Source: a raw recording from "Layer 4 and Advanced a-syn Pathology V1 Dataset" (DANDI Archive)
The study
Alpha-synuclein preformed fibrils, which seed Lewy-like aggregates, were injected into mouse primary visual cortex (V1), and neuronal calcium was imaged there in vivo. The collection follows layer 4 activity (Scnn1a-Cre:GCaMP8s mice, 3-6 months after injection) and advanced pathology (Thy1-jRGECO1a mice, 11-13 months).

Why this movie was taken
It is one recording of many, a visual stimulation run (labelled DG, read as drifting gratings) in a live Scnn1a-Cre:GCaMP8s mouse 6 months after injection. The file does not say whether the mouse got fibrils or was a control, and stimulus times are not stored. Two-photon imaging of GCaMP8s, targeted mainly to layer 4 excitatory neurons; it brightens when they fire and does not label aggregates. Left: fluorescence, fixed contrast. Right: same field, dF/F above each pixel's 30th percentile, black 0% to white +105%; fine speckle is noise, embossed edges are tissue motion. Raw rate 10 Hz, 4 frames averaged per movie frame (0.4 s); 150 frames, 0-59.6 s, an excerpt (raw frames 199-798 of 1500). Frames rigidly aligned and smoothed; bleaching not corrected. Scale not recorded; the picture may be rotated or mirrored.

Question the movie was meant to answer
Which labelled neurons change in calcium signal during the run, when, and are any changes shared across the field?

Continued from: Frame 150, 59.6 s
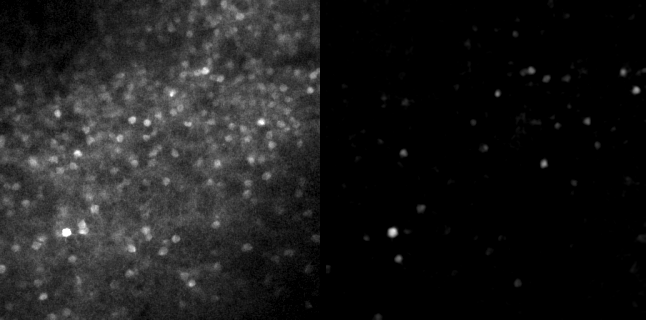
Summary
Layer 4 excitatory neurons receive thalamic visual input and relay it within V1. Spiking admits calcium, which brightens GCaMP8s until the calcium is cleared. Throughout this minute, only a scattered minority of labelled neurons was strongly active at once, and membership kept changing. Some cells fired briefly: a central neuron rose from dark at 50.0 s to the display ceiling by 50.8 s and was weak by 53.6 s. Others stayed bright for seconds, probably through continued firing, such as the neuron right of centre (2.0-8.4 s and again about 31-40 s); a separate neuron just below it was active at 11.6-14.0 s. Several cells repeated at multiples of about 4 s: a lower-centre neuron burst at 1.2, 5.6, 9.6 and 13.2 s, then at 20.8, 28.8 and 52.8 s, and a lower-left neuron at 19.6, 23.6, 27.2, 30.8 and 34.8 s and later.

Beneath this, diffuse signal rose and fell by about 10% every 4.0 s, keeping the same phase to the end, with deep lows at 10.4, 18.4, 33.2 and 50.0 s. Lateral tissue movement did not follow this cycle. A slow dimming of roughly 10% over the minute, from bleaching or focus drift, lowers late values.

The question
The movie answers much of this. Scattered neurons across the band and lower field brighten at different times, as in the lower-left pair (57.6-59.2 s) and three lower-centre neighbours peaking in turn (51.6-52.8 s). Some distant cells rise together (2.0-2.4 and 54.4-55.6 s), so small groups may share input. Two things are shared: the diffuse 4 s fluctuation across nearly the whole field, and the same 4 s timing in about a tenth of the active somata, at differing phases, once surrounding and field-wide signal is removed. This points to a repeating external input, most probably the gratings cycle. Without stimulus times, no response can be assigned to a particular grating, and without treatment or a known control no alpha-synuclein effect can be judged.

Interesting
1. The 4.0 s timing is not peculiar to this mouse. Five of six recordings labelled DG show it in the diffuse signal, and somata in other mice, most clearly in the sixth recording, lock to it as well. Movement or arousal would hardly share one exact period across animals. Neuropil in mouse V1 is known to respond reliably to drifting gratings and coherently over at least 200 µm in layer 2/3 (PMC5519560). I am confident of the timing and fairly confident of a stimulus origin, but uniform drops such as 18.4 and 50.0 s may include a brightness or focus change. Stimulus and running records, plus a calcium-independent reference fluorophore, would separate these.

2. Close neighbours often fire at different times (7.2-8.4, 41.6 and 51.6-52.8 s), even when each may follow the 4 s cycle. This fits mixed tuning among adjacent cells; other work finds only weak clustering of tuning, over about 40 µm (PMC4974656). I am fairly sure of the separate timing. Tuning curves over repeated trials, with neuropil subtraction, would test it.

3. Prolonged and brief responses coexist. The long ones could mean sustained drive, raised excitability or slow calcium clearance; display saturation limits my confidence to moderate. Targeted electrical recording during imaging would distinguish firing from clearance, and comparison of fibril and control mice, with aggregates labelled afterwards, would test a link to pathology.

